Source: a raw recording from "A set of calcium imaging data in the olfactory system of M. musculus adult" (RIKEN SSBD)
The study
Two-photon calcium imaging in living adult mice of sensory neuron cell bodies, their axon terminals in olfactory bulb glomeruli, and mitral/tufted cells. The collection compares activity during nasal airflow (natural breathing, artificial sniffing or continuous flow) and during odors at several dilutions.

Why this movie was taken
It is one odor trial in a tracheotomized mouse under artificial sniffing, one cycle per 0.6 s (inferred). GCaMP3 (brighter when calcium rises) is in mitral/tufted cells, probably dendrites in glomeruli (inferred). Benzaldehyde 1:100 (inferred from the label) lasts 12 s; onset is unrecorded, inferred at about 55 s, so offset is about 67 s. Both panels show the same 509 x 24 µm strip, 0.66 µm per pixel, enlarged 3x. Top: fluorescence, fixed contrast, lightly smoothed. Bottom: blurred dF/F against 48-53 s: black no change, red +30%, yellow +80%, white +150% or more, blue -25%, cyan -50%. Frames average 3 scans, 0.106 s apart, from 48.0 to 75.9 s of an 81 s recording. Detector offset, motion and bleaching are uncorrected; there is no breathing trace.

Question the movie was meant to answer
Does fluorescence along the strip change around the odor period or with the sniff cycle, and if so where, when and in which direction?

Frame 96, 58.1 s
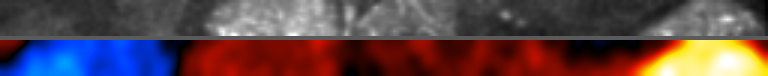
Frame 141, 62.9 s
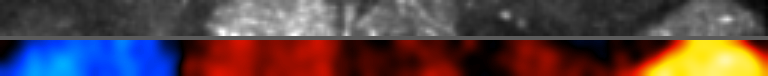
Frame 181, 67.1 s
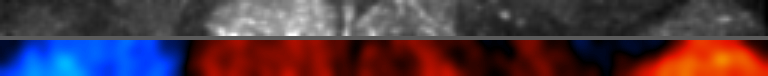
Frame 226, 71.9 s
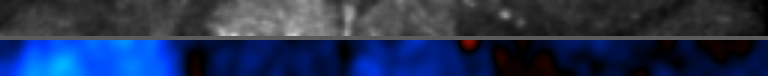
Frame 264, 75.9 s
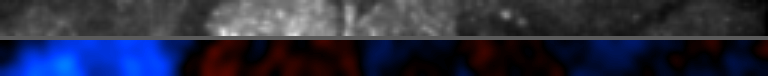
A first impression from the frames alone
A gap element brightens after odor offset while both flanking glomeruli go below baseline. Seen: from about 67.8 to 69.4 s a small wedge in the gap rises above baseline, strongest near 69.4 s, then fades by about 70.3 s. Both adjoining glomeruli are below baseline, and the thin structure also looks brighter in the fluorescence panel. A weaker positive trace sits there in some in-odor frames when the neighbour is in its trough (about 63.1 and 65.5 s). The notes call the gaps quiet. Inference: it could be an external tufted soma or dendrite with an offset or rebound response, or a process belonging to another glomerulus. It is spatially opposite to its surroundings, so it is not neuropil spill-over.

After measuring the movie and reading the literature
Small gap spot brightens when odor stops
In one trial, just after the smell was turned off, a spot about 9 micrometres wide between two olfactory bulb glomeruli brightened for about two seconds while the glomeruli on both sides dimmed; this resembles a known kind of odor-OFF response, but only one of three repeat trials showed a clear, smaller rise.

When the odor ends, the two glomeruli beside the gap fall to about 20% below rest. Between them, at the top edge of the strip, a small region does the opposite. It starts to brighten at about 67.5 s, about one sniff after the last large odor peak in the left glomerulus, reaches about +65%, and is nearly gone by 70.5 s. The rise is about four times the largest bump at any other time at that spot, and none of 605 other boxes along the strip comes near it. That is one event in one trial.

The repeats are weak. In the three other benzaldehyde trials the tissue sits 3-4 um higher, so the core of the spot is cut off. Trial 7 shows a clear, smaller rise at the same place and time. Trial 8 shows only a slower fall, and trial 6 shows nothing. So 1 of 3 supports an odor-offset response, and the 2 that do not are compatible with either a missed core or a chance event.

The rising region is not quite what the first reader described. It is about 9 um wide, the size of a small cell body or thick dendrite, and centred at or beyond the border. The bright thin body below it hardly rises above its in-odor level. The faint signal during odor is sustained, with slow humps, rather than a response to neighbour troughs.

Motion within the plane does not explain the main event. The measured vertical wobble is below 0.4 px, which predicts at most a 2% change, and the rise is the same before and after registration. Focus change cannot be measured, but a sharp spot about 100 um away stays steady. Averaging three scans and light smoothing can spread a signal in time and space but cannot create a 2 s, one-signed rise. The blue-red display exaggerates contrast with the neighbours, so the grey panel was used. Cropping to a 24 um strip is the main limit: it hides the cell and biases its apparent shape.

The best reading is an OFF response of one juxtaglomerular element, about 60% likely. Calcium origin, cell type and cause, whether disinhibition or input from another glomerulus, are untested.

Such cells are already described: PMC3578271 reports calcium rises tied to odor offset in about 3% of responding juxtaglomerular cells. What is left as new is one example with the opposite sign to both neighbours. The source paper could not be found.

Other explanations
1. Spontaneous transient that happened to fall at offset, about 25%. For: only 1 of 3 other trials rises; slow in-odor humps of about +20% occur at the same place in T10; flickering puncta at about x480 are active at rest and also score near offset (0.052-0.056 in T10 and T7, 0.062-0.071 in T8). Against: the T10 event is about 4 times the largest bump at any other time there, and trial 7 rises at the same time.

2. Motion within the plane, below 3% for T10. The x drift is about -1 px, slow, and shared with trials 6 and 8. dy moved from about -0.19 to +0.17 px around the event. Shifting the rest image by 0.4 px changes the spot by at most 2%, by 1.3 px sideways about 1%, and even a 3 px vertical shift gives only 23%. The tracker catches a real jerk in trial 7 at 60.2 s. Trial 7's small rise is less safe: a -1 px shift would give +6%, though the measured shift was about +0.2 px, which predicts a fall.

3. Axial motion, about 6%. Not measurable in one plane. Against: a sharp spot about 100 um away is steady (0.465, then 0.473) and no other box exceeds 0.054.

4. Vessel shadow or moving fluorescent debris, about 6%. Not excluded.

5. Neuropil spill-over: excluded by sign, both neighbours fall.

6. Display, averaging or excerpting: see the report; not the cause of the T10 rise.

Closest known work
PMC3578271 (opened), the nearest: in vivo two-photon imaging of mouse juxtaglomerular neurons. Same: cells with a transient calcium rise at odor offset, shown with three stimulus durations to follow the offset; 3% of 1073 responding cells and 2% of 91 responding glomerular regions; 4 of 7 inhibited cells rebound. Differs: Fura dye labelling in the imaging shown, other odors; here GCaMP3 with inferred M/T expression, artificial sniffing, and one partly seen element that is mildly up during odor. Left as new: only this single example and its opposite sign to both neighbours.

PMC6597857 (opened at search words): artificial inhalation, M/T and juxtaglomerular imaging; no offset rise in the passages read.

PMC4219419, PMC8059884, PMC5890244 (opened at search words): tufted fast on/off kinetics, slow return of glutamate after offset, diverse sister-cell responses; no matching element in the passages read.

PMC6397952 (abstract only): some M/T cells respond to concentration decrements, likened to OFF cells; related in kind.

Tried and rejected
- My first count of 2 of 3 repeats used a statistic that compared the offset window only with later times. Requiring a rise above the earlier level too removes trial 8.
- "Five times larger than any other bump" held for the quiet periods of one statistic (0.388 against 0.073); over all times it is about four times (0.358 against 0.089).
- The rank-2 bumps in trials 6 and 8 partly reflect a surround that falls while the element falls less.
- A first event scan, using regression on glomerular traces, missed the known bump because the regressors absorbed it; discarded.
- Fixed, unaligned regions suggested that the other trials lacked the event; aligning them showed that its core is out of the strip.
- Sniff locking of the element is weak (0.02-0.04 against 0.12-0.22 in the left glomerulus) and was not interpreted.

